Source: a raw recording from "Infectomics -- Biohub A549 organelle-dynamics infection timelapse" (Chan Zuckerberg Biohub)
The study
Live A549 human lung adenocarcinoma cells carrying fluorescent reporters are imaged over time on Mantis, a combined label-free and light-sheet microscope, to follow cell organisation during flavivirus infection. With this marker, the archive filmed 16 fields of Zika virus infection at MOI 5 (well B4) and 4 uninfected control fields (well A4).

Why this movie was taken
It is one infected field from well B4, not chosen for what it shows. Left panel: fluorescence, with G3BP1 in green (a cytosolic protein that gathers in stress granules) and the infection reporter pAL17 in magenta. From general knowledge, not the record, such flavivirus sensors are anchored in the endoplasmic reticulum and move into the nucleus once cut by the viral protease. Right panel: label-free phase of the same field, one plane. 67 frames, 30 min apart, from 3 to 36 h after infection (taking the archive's time as the first frame); 0.227 µm per pixel. Fluorescence is a projection that may not span the whole cell depth, shown with gamma 0.7; the brightest parts can saturate. Bleaching, drift and focus are uncorrected. Fields of one well may overlap, so they are not independent replicates.

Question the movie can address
Do the distributions of G3BP1 and the infection reporter, and the cells' shape and number, change over this period, and if so when and in which cells?

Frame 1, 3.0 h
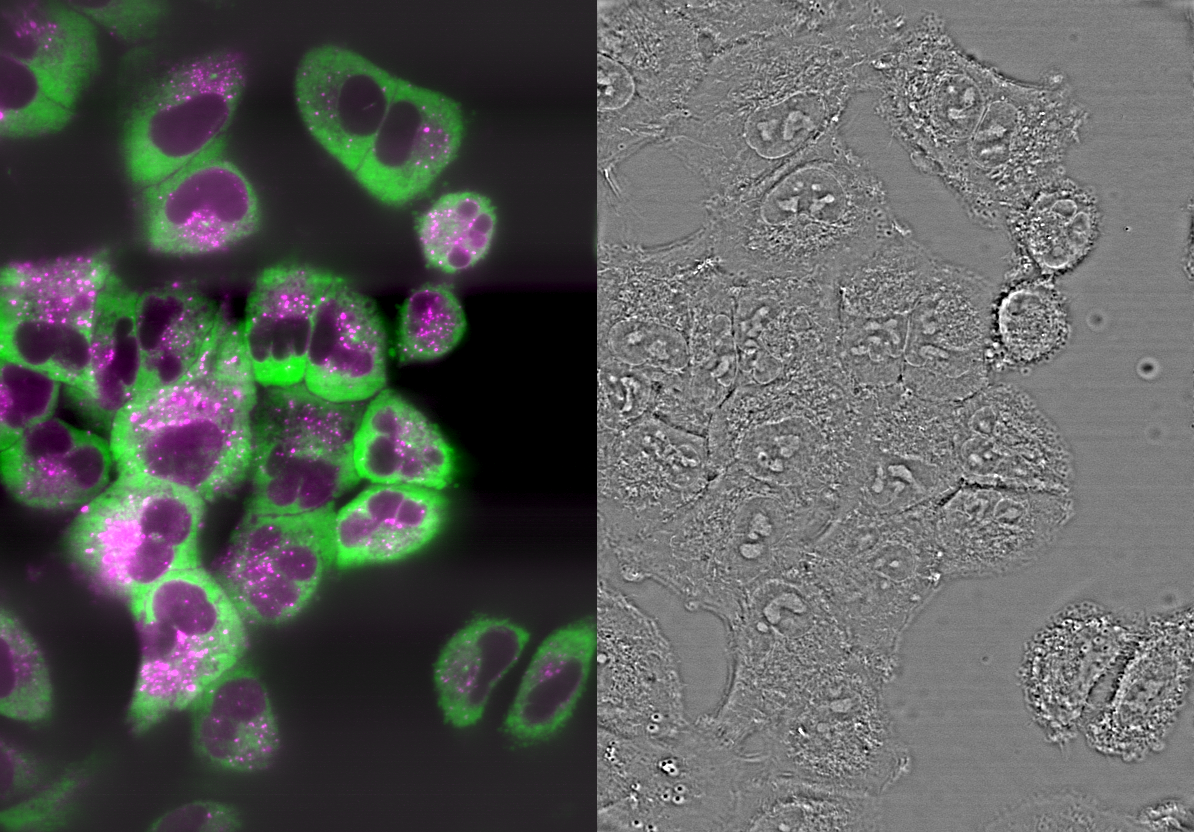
These A549 cells are a lung epithelial line growing as a flat, cohesive island, and at 3 h they still look like cells whose cytoplasm has not visibly been reorganised by Zika virus. G3BP1 is an RNA-binding protein that stays dispersed while translation runs normally. When initiation stalls, it condenses with untranslated mRNA into stress granules, a response that flaviviruses including Zika are known to limit in other work (PMC6613768). Here G3BP1 fills the cytoplasm smoothly, is excluded from the nuclei, and forms no clear granules, so there is no sign of a stress-granule response yet.

The infection reporter lies mostly outside the nuclei, as puncta and perinuclear haze that vary greatly between cells. This fits an uncleaved, membrane-associated sensor; the puncta are probably reporter in vesicles, lysosomes or aggregates rather than viral structures. The weak nuclear signal in several cells could be overlying cytoplasm in the projection, so it is not evidence of cleavage.

Most cells are spread, with prominent nucleoli in phase, and many nuclei are lobed or indented in fluorescence. Two cells at the island's margin are rounded, but their lobed, G3BP1-free nuclei are intact, so they are loosely attached or unhealthy rather than in mitosis. The movie can now test whether viral protease activity drives reporter into nuclei, and whether G3BP1 condensation or cell loss accompanies it.

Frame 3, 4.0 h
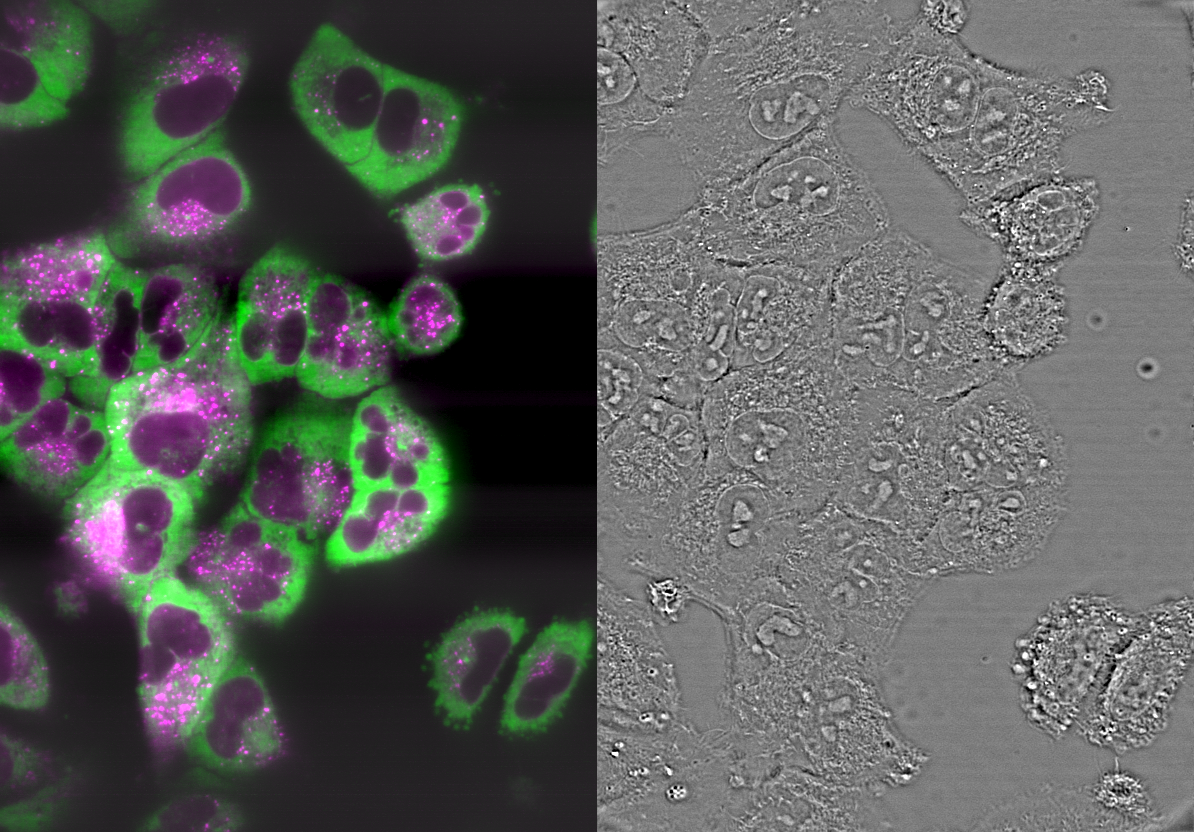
The cells are still in an early phase with no detectable protease readout: the reporter stays in cytoplasmic puncta and does not build up in any nucleus, and G3BP1 remains diffuse with no convincing stress granules. At 4 h, incoming genomes may be starting translation, but probably too little protease has accumulated to shift the reporter.

What does change is cell mechanics and organelle position. The two G3BP1-bright cells at the island's free edge close the cleft between them by 3.5 h and stay pressed together, most simply by renewed contact; fusion cannot be judged from this view. Their nuclei and several neighbours' shift and change lobe outline, as expected if cytoskeletal forces act on deformable nuclei. In the large central cell, reporter gathers beside the nucleus, consistent with vesicle transport toward the microtubule-organizing centre.

The two rounded marginal cells persist with lobed, G3BP1-free nuclei, and the upper one becomes more irregular. The separate pair blebs more at its edge, but no cell is clearly lost.

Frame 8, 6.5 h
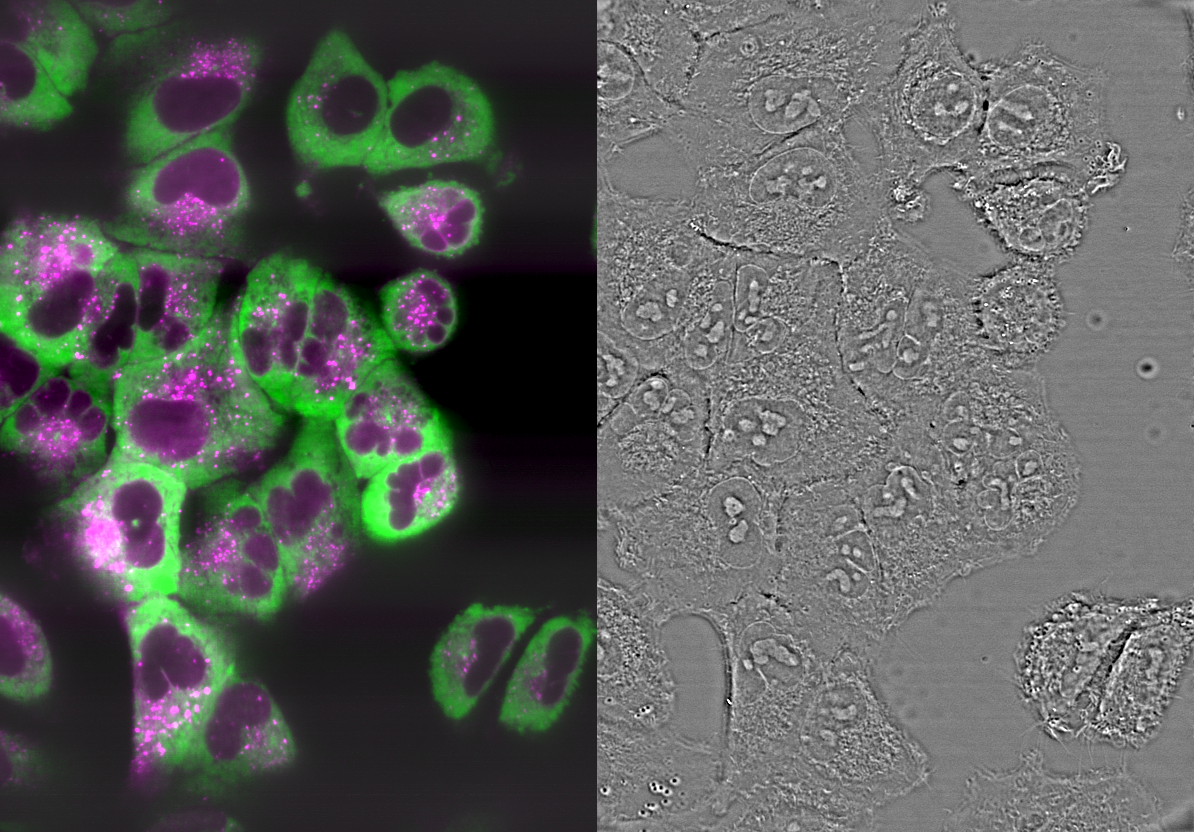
The infected island is still remodelling mechanically, with no detectable sign of viral protease activity: nuclei keep only their earlier dim reporter signal, and G3BP1 stays diffuse without convincing stress granules. This does not show that the cells are uninfected, only that any protease made so far has not relocated the reporter.

The large central cell loses its bright perinuclear G3BP1 and reporter haze by about 5.5 h, as its cytoplasm extends and discrete reporter puncta scatter through it. Thinning as it flattens probably explains the dimming better than protein loss, and the gathering I described earlier was transient. In the free-edge pair, the upper cell dims by 6 h while its partner stays bright, arguing against fusion because shared cytoplasm should even out G3BP1.

The uppermost pair partly separates by 6.5 h, probably through contraction or migration. The detached pair blebs less and shows fine edge fibres, consistent with improved adhesion. Both rounded marginal cells persist, so there is still no clear cell loss.

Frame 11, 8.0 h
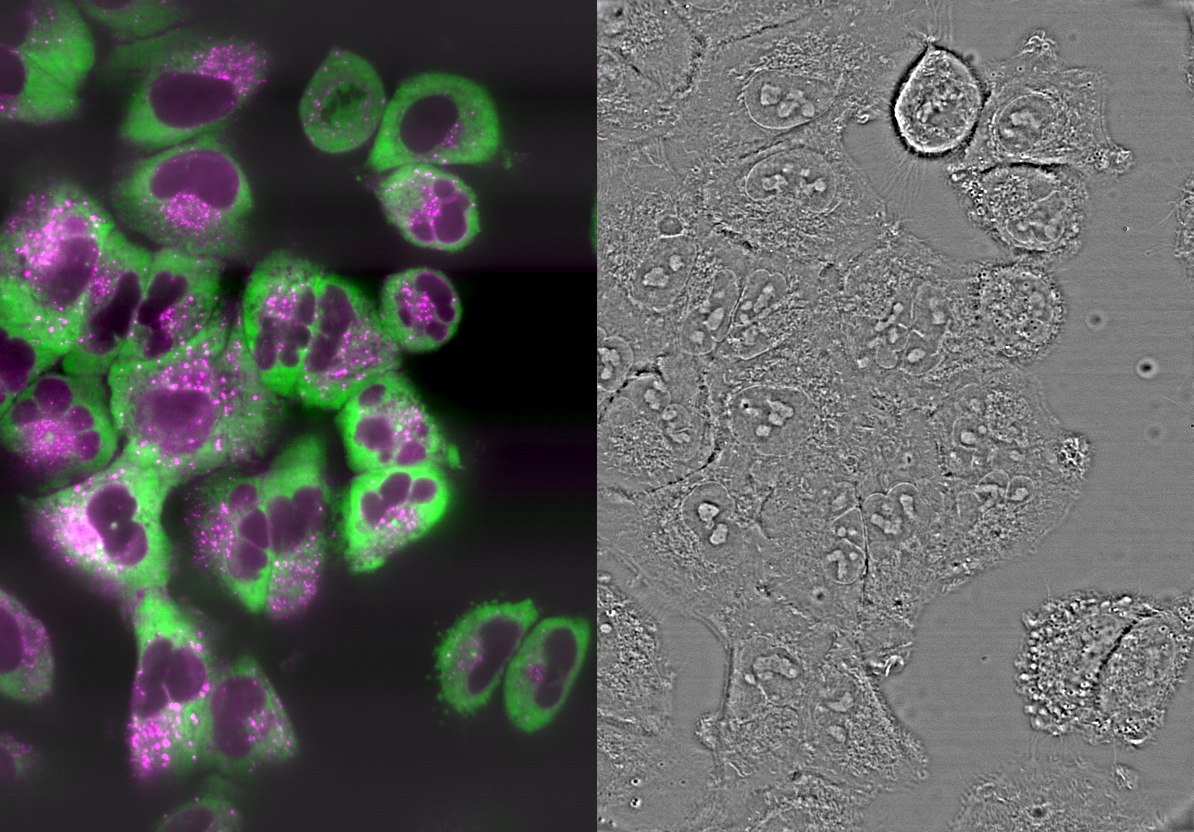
One cell of the uppermost pair has probably entered mitosis, which would show that at least this cell can still run its division programme 8 h into infection. It pulls in its edges to concave, pointed corners by 7.5 h, then rounds up within the next 30 min, leaving fine retraction fibres. Its smooth, G3BP1-free nucleus is replaced by a smaller, irregular dark zone, as expected if the nuclear envelope has broken down and cytosolic G3BP1 now surrounds condensed chromosomes. Dying cells also round up, so separation into daughters is the test.

Elsewhere G3BP1 remains diffuse without convincing stress granules. The large central cell's nucleus looks hazier from 7.5 h, but reporter puncta and G3BP1 also overlie it, so shifting cytoplasm explains this better than protease cleavage.

One cell of the detached pair blebs heavily again from 7.5 h, so the improved adhesion I inferred was at best transient. No cell is clearly lost.

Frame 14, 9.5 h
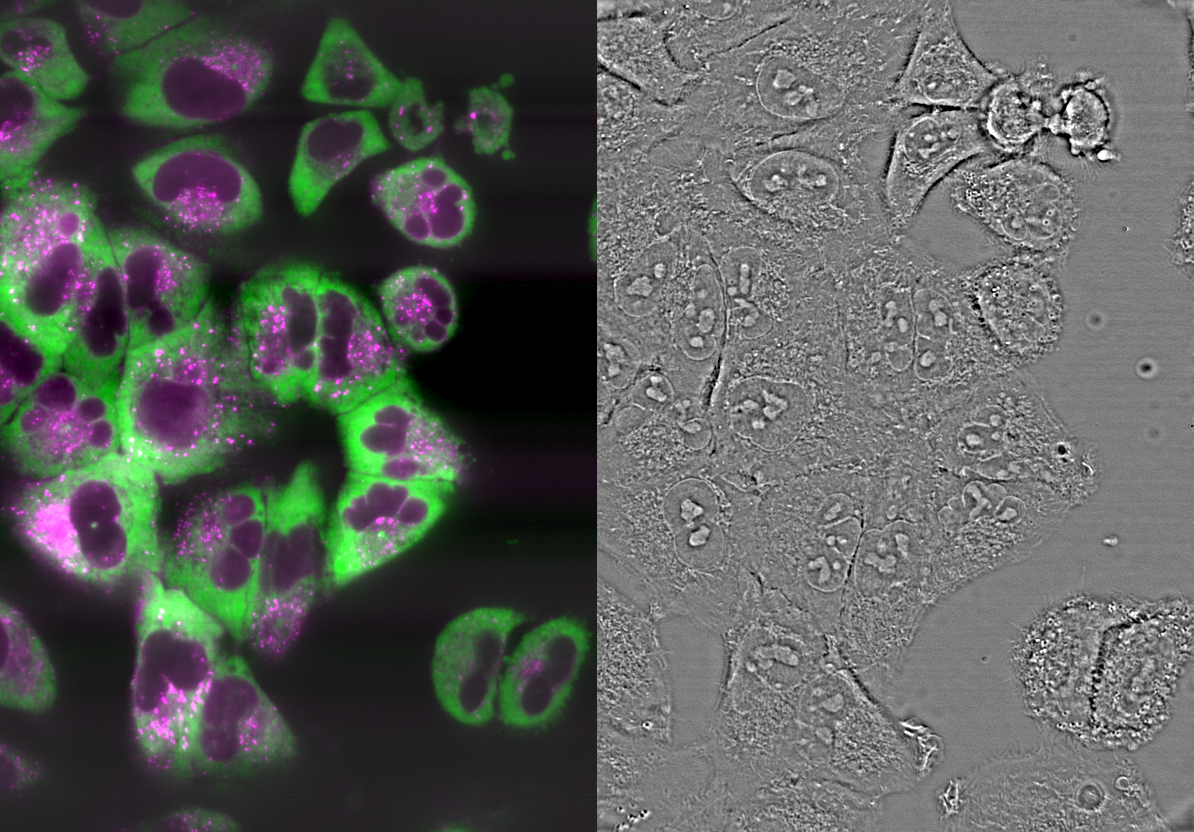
The uppermost pair is proliferating: both cells divide in succession, which confirms the mitosis I inferred at 8.0 h and shows that division can still be completed in this infected culture. The first rounded cell has split into two daughters by 8.5 h. By 9.0-9.5 h they are spreading into angular shapes, with clear G3BP1-free nuclei, as expected once the nuclear envelope reforms and excludes cytosolic protein. Its neighbour still has an intact nucleus at 8.5 h, rounds up by 9.0 h and by 9.5 h has become two small cells joined by a narrow bridge. Their edge blebs fit the cortical contractility of cytokinesis, though this second division is not yet complete. Whether either cell carries virus is unknown.

Reporter puncta pass into the daughters, and no nucleus gains a convincing reporter signal. The hazy nucleus of the large central cell is essentially unchanged, and G3BP1 remains diffuse. In the detached pair, the blebbing cell's G3BP1 outline smooths by 9.0 h, so its blebbing again looks episodic rather than terminal.

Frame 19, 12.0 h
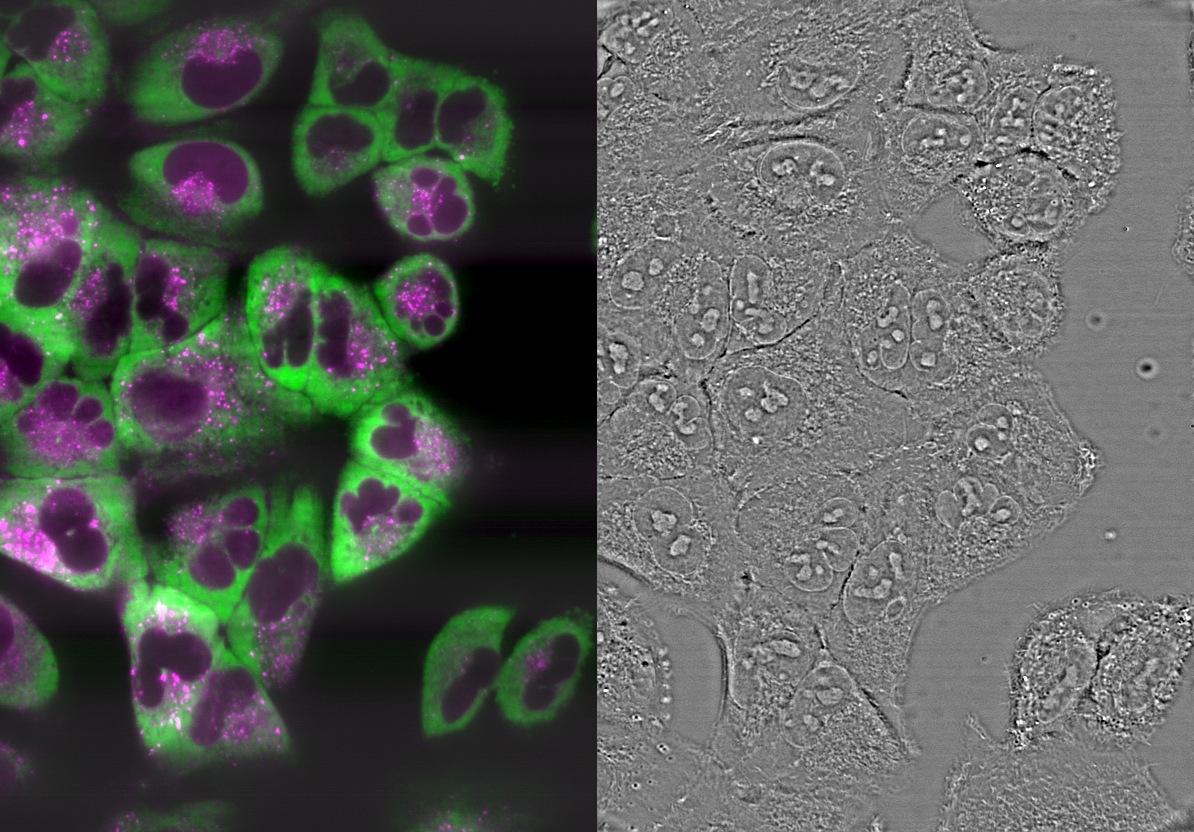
The second division finishes, so the original upper pair has become four cells, and the cell-cycle machinery has now run to completion twice in this infected culture. The late pair has G3BP1-free nuclei by 10.0 h, showing that the nuclear barrier is back. It spreads through 10.5-11.0 h, as nucleoli become distinct in phase, which suggests ribosome production is resuming. By 12.0 h the four daughters form a compact sheet against the upper rounded cell, probably rebuilding cell-cell contacts.

Elsewhere, remodelling is gradual. In the lower part of the island, one nucleus beside a strongly lobed neighbour changes from narrow and obscured to a broad oval, probably through altered cytoskeletal load or turning. One cell of the detached pair becomes tapered and angular by 12.0 h, fitting renewed anchorage.

No nucleus gains a sustained reporter signal and G3BP1 remains diffuse, so neither protease activity nor a stress-granule response is detectable. Both rounded marginal cells persist, with no clear cell loss.

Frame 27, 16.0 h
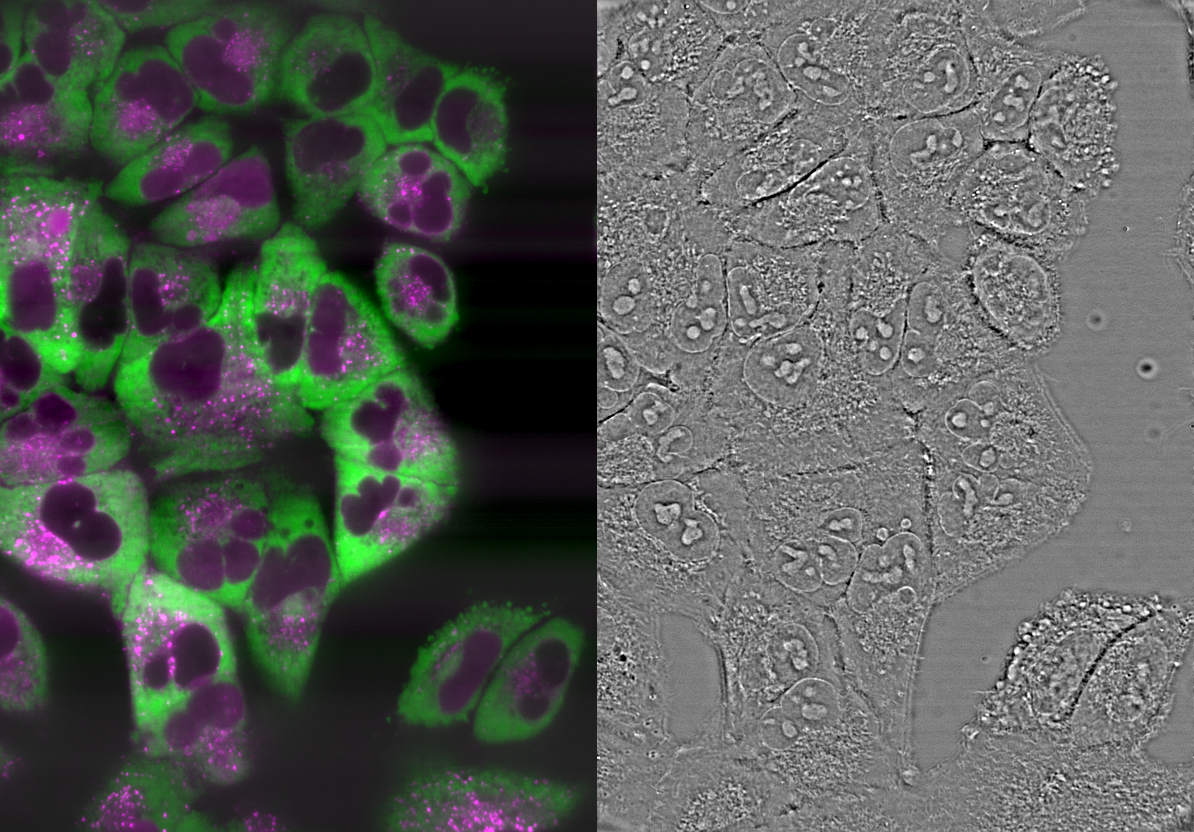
Proliferation continues: the two neighbouring cells inside the upper edge of the island divide in sequence. The upper one rounds by 13.5 h and has two daughters by 14.5 h. The cell below rounds at 14.5 h and has divided by 15.5 h. By 16.0 h both sets of daughters have clear G3BP1-free nuclei and are respreading among their neighbours, so mitosis remains possible 13-15 h into exposure.

The large central cell's nucleus becomes sharply dark by 13.5-14.0 h as puncta move to one side, supporting overlying cytoplasm as the source of its earlier haze. The lower daughters' nuclei carry modest reporter signal, but so did their parent's. In one cell deeper in the island, a compact, rounded reporter body brightens beside the main nucleus; it could be a nuclear lobe, micronucleus or aggregate, so protease activity remains unproven.

One cell in the lower island develops small G3BP1-free vacuoles, with matching vesicles in phase. Zika causes vacuolation in other work, but so can ordinary endosomal swelling. The detached pair blebs strongly again, yet survives. G3BP1 stays granule-free.

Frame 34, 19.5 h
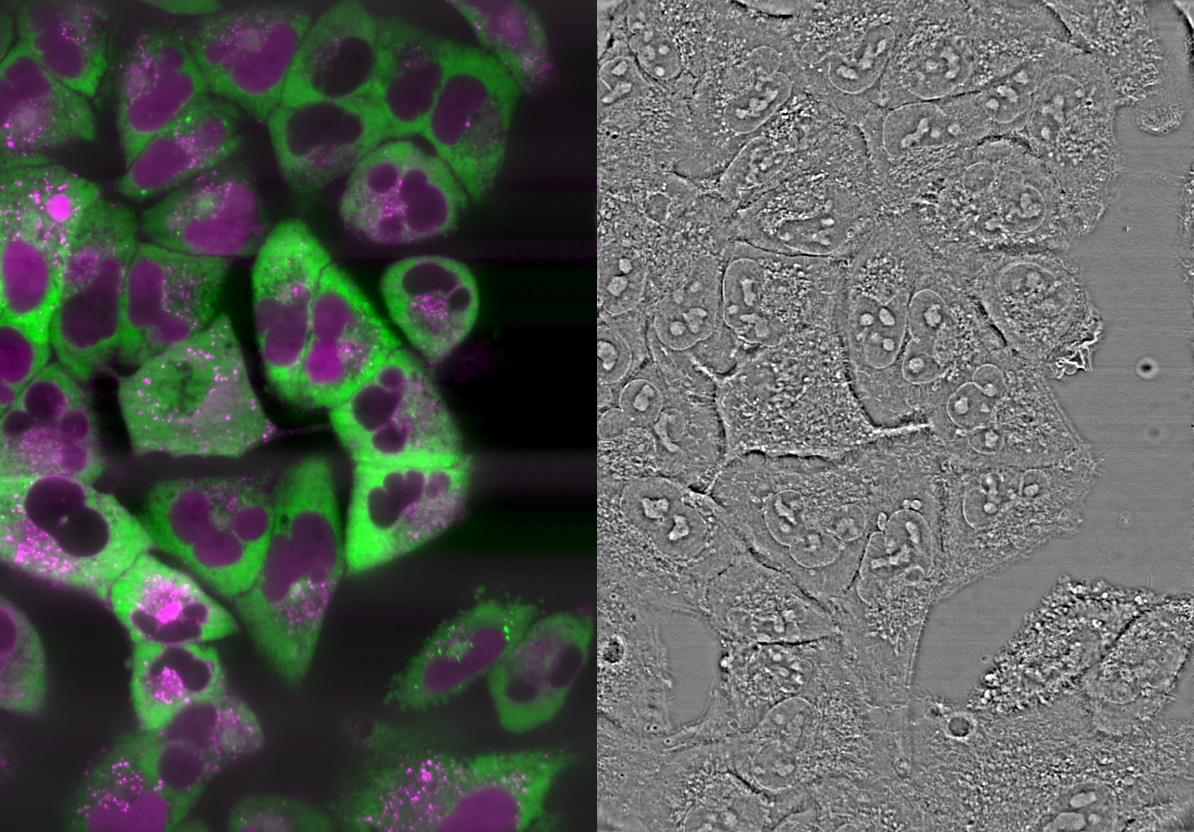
Reporter now builds up inside some nuclei, the first change that fits viral protease activity. The rise is gradual and starts by about 16.5-17 h: the right cell of the bright pair nearly doubles its nuclear reporter between 14 and 18 h, its partner climbs from 16.5 h, and so do the large central cell and one of the upper-island daughters. A cell at the opposite side of the island follows, its signal about doubling between 18.5 and 19.5 h. The lobed nuclei of the free-edge pair stay dark, so a uniform brightness drift is unlikely, and uninfected fields of this experiment show no such filling. Asynchronous cleavage is therefore the likeliest reading, though leakage from stressed membranes remains possible.

The central cell then enters mitosis. At 19.0 h its nucleus loses reporter and gains G3BP1; by 19.5 h its edges retract, leaving a fibre and an irregular dark chromosomal region. Nuclear-envelope breakdown explains this exchange and supports a soluble nuclear reporter pool, rather than overlying cytoplasm.

A lower-island cell, whose nucleus was still dark, rounds by 18.0 h and is cleaving with vigorous blebbing at 18.5 h. Its daughters re-form G3BP1-free nuclei by 19.0 h, with reporter clustered beside them. Apart from a few tiny specks in the upper island, G3BP1 forms no convincing stress granules, and both marginal cells persist.

